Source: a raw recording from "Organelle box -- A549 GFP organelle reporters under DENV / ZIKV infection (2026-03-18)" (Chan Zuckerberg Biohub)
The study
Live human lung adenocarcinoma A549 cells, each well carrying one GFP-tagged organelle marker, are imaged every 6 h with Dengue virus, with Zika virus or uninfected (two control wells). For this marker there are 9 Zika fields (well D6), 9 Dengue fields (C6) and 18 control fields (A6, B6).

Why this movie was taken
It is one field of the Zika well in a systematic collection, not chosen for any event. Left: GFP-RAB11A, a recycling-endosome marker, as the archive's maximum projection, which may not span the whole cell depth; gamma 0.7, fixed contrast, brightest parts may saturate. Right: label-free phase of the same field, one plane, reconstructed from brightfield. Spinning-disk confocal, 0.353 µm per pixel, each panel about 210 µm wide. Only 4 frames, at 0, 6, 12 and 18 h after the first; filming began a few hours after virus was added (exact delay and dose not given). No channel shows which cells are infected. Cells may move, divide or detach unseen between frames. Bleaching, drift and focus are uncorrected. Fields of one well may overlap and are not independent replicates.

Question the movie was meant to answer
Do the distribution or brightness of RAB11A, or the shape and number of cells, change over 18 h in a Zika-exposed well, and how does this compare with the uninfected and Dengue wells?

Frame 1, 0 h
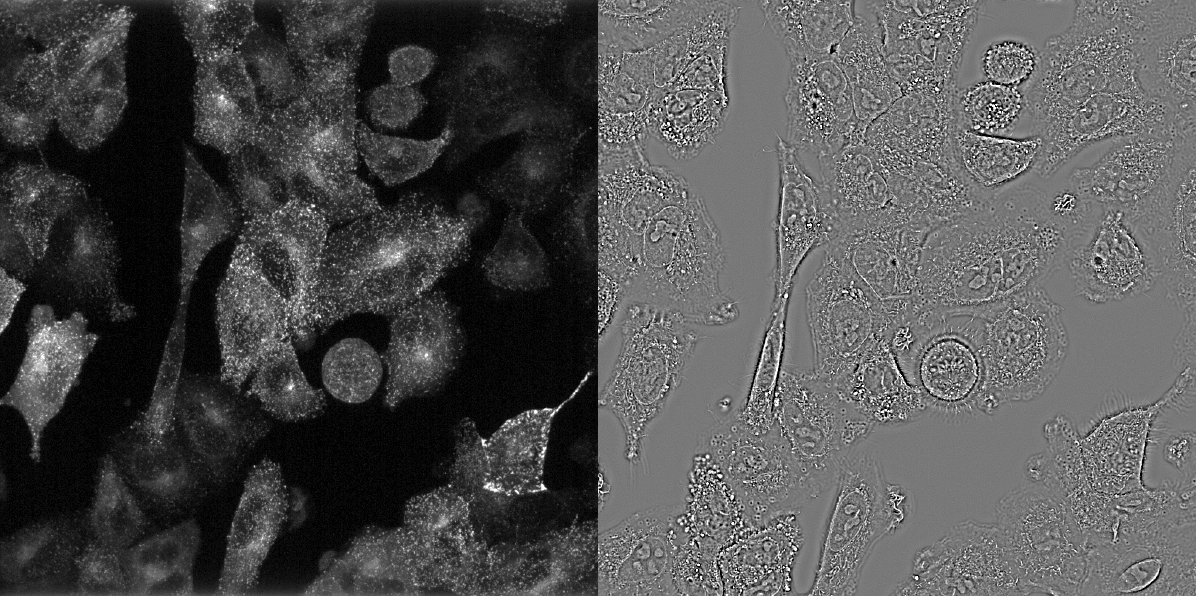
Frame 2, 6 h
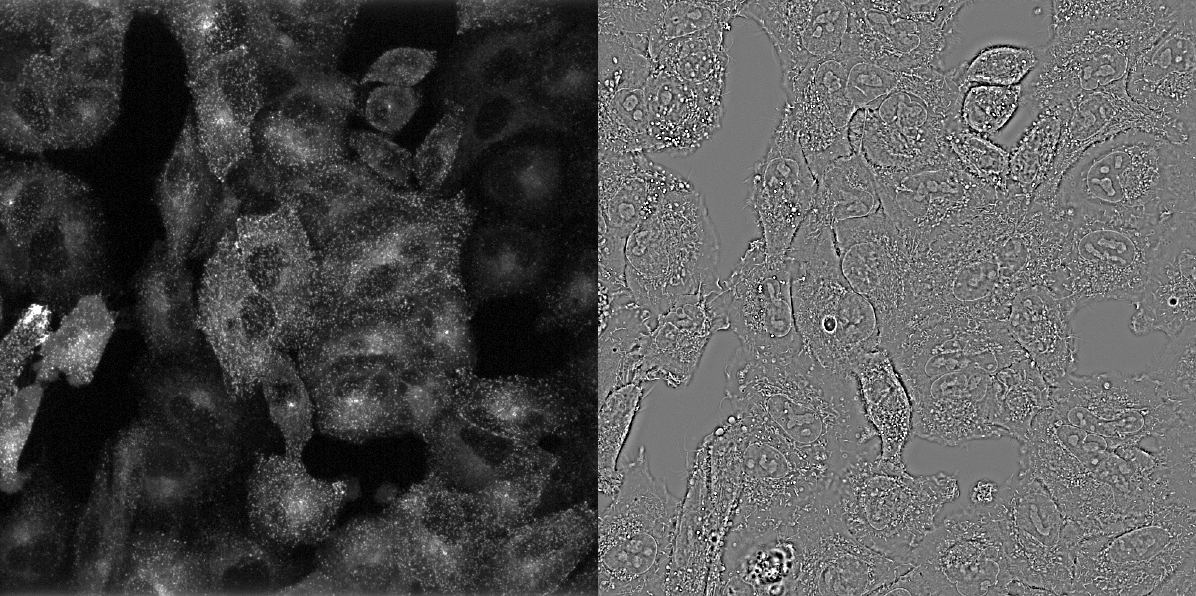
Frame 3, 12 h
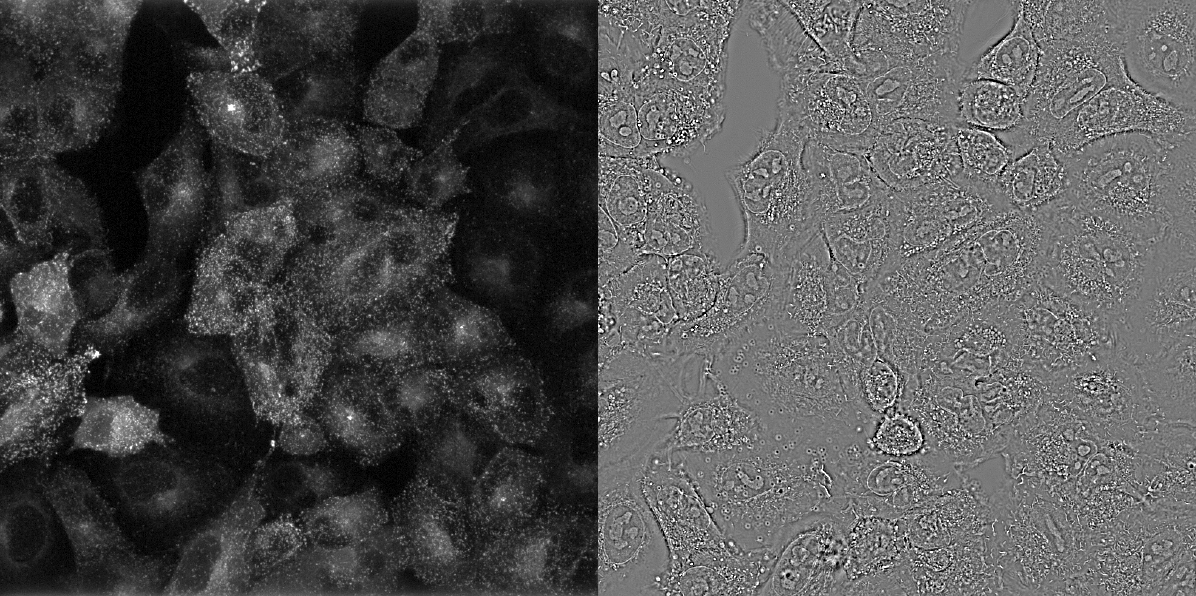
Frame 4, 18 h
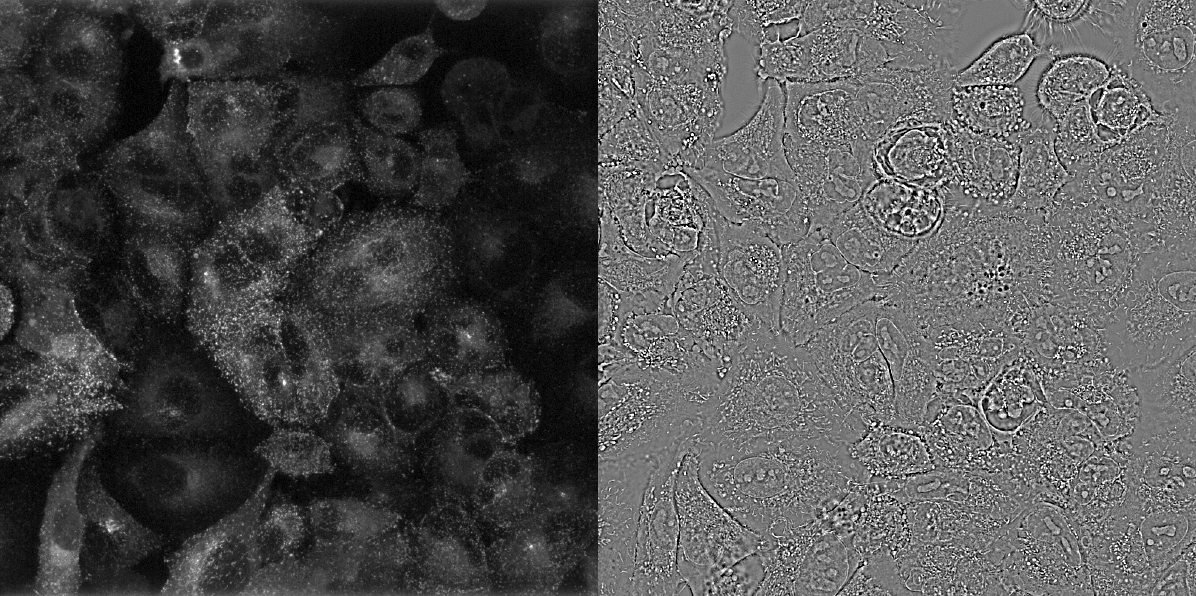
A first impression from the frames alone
Late rounded cells with clear spaces or a body inside a rimmed space. Seen: by 18 h several cells in a nearly closed layer are rounded, coarse or heaped, and at three sites a body sits inside clear spaces bounded by an outer rim; these forms are absent or rare earlier. The notes give coarse refractile cover of 4-6% until 12 h and 16% at 18 h, with a similar rise in a second Zika field and 1-2% in three uninfected fields. Known: Zika causes heavy vacuolation in some cells, and entosis occurs in some adherent cancer lines. Inference: vacuolating or dying infected cells, cell-in-cell structures, or shrunken cells pulling away. One well and one focal plane cannot separate these.

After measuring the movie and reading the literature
Late coarse, rounded cells in Zika well
At 18 h three of three fields from one Zika well show more coarse, rounded or heaped cells than at the start, unlike two uninfected fields and one Dengue field; this fits known Zika damage, but infection, death and cells inside other cells were not tested.

Three things could not be tested: which cells are infected, which are dead, and whether any body lies inside another cell. What follows is morphology.

The structures reported are there. In the last frame a touching pair, an upper-right body, a lower-right cell and a far-left cell are rounded or coarse, several beside smooth rimmed spaces. The same places held flat cells six hours earlier, but unseen movement means these may be different cells.

The late rise repeats within the Zika well. In three of three Zika fields coarse texture is highest at 18 h under nine of nine filter settings; it does not rise comparably in two uninfected fields or one Dengue field. The Dengue field is equally crowded, so crowding alone is a weaker explanation, though this rests on one field. Several measurements pull the other way: at the loosest cut-off one Zika field equals Dengue, Dengue at 12 h has as many coarse patches as the main field at 18 h, and its fine texture is the highest.

Scoring shuffled patches gave twelve with rimmed or clear spaces, all Zika at 18 h, representing about eight or nine structures, roughly six with a body. Heaped or dead patches were mostly Zika, 16 of 17, but nine came from one field and six preceded 18 h. I was not fully blind, and the detector missed a Dengue clear gap. Clear spaces are therefore not Zika-specific.

Most measured spaces have less RAB11A signal than their surroundings, but so does the Dengue gap, and one left-side pocket does not. They could be gaps between retracted cells or large vacuoles.

Could processing produce this? The reconstruction's filtering and fixed contrast sharpen rims, so rim brightness itself should not be read as membrane. It would not create bodies in one condition only; clipping is under 1% per side and no linked focus trend appeared. Because GFP is a maximum projection while phase is one plane, signal above or below a space can fill it, and stacked cells can mimic engulfment. The RAB11A-rimmed body in a second Zika field is exposed to exactly this problem. Frames six hours apart hide the transitions.

The nearest paper I opened reports rounding of Zika-infected A549 cells from about 24 h, compatible with this timing. Early cytopathic effect is therefore the likeliest account, about 60%, inferred from one well of unknown dose. What remains new is a description of the spaces. Blind scoring of all fields, with replicate wells, z-stacks, viral and death stains, would decide it.

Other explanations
Probabilities are for the main cause of the forms, except where marked.
1. Crowding, well-to-well difference or virus-independent death, about 25%. For: one well; uninfected fields still have gaps at 18 h; Dengue has a similar clear gap. Against: fully covered Dengue stays near 5-7% coarse cover.
2. Zika-type vacuolation or paraptosis-like death, about 10% as main cause, perhaps 25% as contributor. For: lower cell of the pair is packed with coarse bodies; a flat cell at ~395,275 has a dark-granule cluster; vacuolation reported in other cells. Against: most spaces are single wedges or crescents beside a body. Needs an ER or membrane marker; not available.
3. Cell-in-cell or corpse engulfment, about 5% as main cause, about 10% in at least one site. For: 1 body in a multiple rim (main 308,165) and 1 round body with a GFP-bright rim and dark centre (ZIKV_2 ~409,350). Against: enclosure cannot be tested with one phase plane and a projected GFP; the ring may be cytoplasm around a small cell's nucleus.
4. Mitosis, under 5% for these forms: mitotic or paired cells in the controls are smooth and lack coarse contents and pockets.
5. Focus or display artefact, under 5%; see full report.

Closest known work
Nearest: PMC9431523 (opened): A549 with Zika MR766 at MOI 1; impedance declines from about 24 h with more cell rounding, detached by about 60 h. Same cell line, virus and rounding. Differs: population impedance and low-magnification images, no RAB11A or rimmed spaces in the passages read. What is left as new is only descriptive: clear spaces beside rounded bodies at 18 h, with low RAB11A signal, not shown to be Zika-specific.
PMC7349056 (opened): Zika in A549; apoptosis in RIG-I knockouts, wild type spared at low dose.
PMC9555206 (opened): Zika vacuoles and paraptosis-like death in neural progenitors; cites Monel 2017 for HeLa, fibroblasts and astrocytes. I tried PMC5470047 (Monel 2017) and could not open it.
PMC6971992 (opened): review of Zika ER-derived vacuolation.
PMC7563411 (opened): entosis review; no virus or A549 link in the passages returned.
PMC7697661 (abstract only): vacuoles and apoptosis in neural progenitors.

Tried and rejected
Smooth rimmed-patch detector: missed the visible lower-right space, so its null is discarded. Translational overlap of the three Zika fields: strongest peaks lie on padding seams, and are 27-48 against 285 for a true overlap, so none found. Fine/coarse frequency ratio as focus check: varies without a condition-linked trend, but is a crude test. GFP dimness to tell vacuole from gap: cannot, since both would be dim and Dengue's gap is dim too. Earlier idea that heaped bodies are a clean Zika discriminator: narrowed, since they concentrate in ZIKV_2 (9 of 17) and 6 of 16 Zika ones precede 18 h.

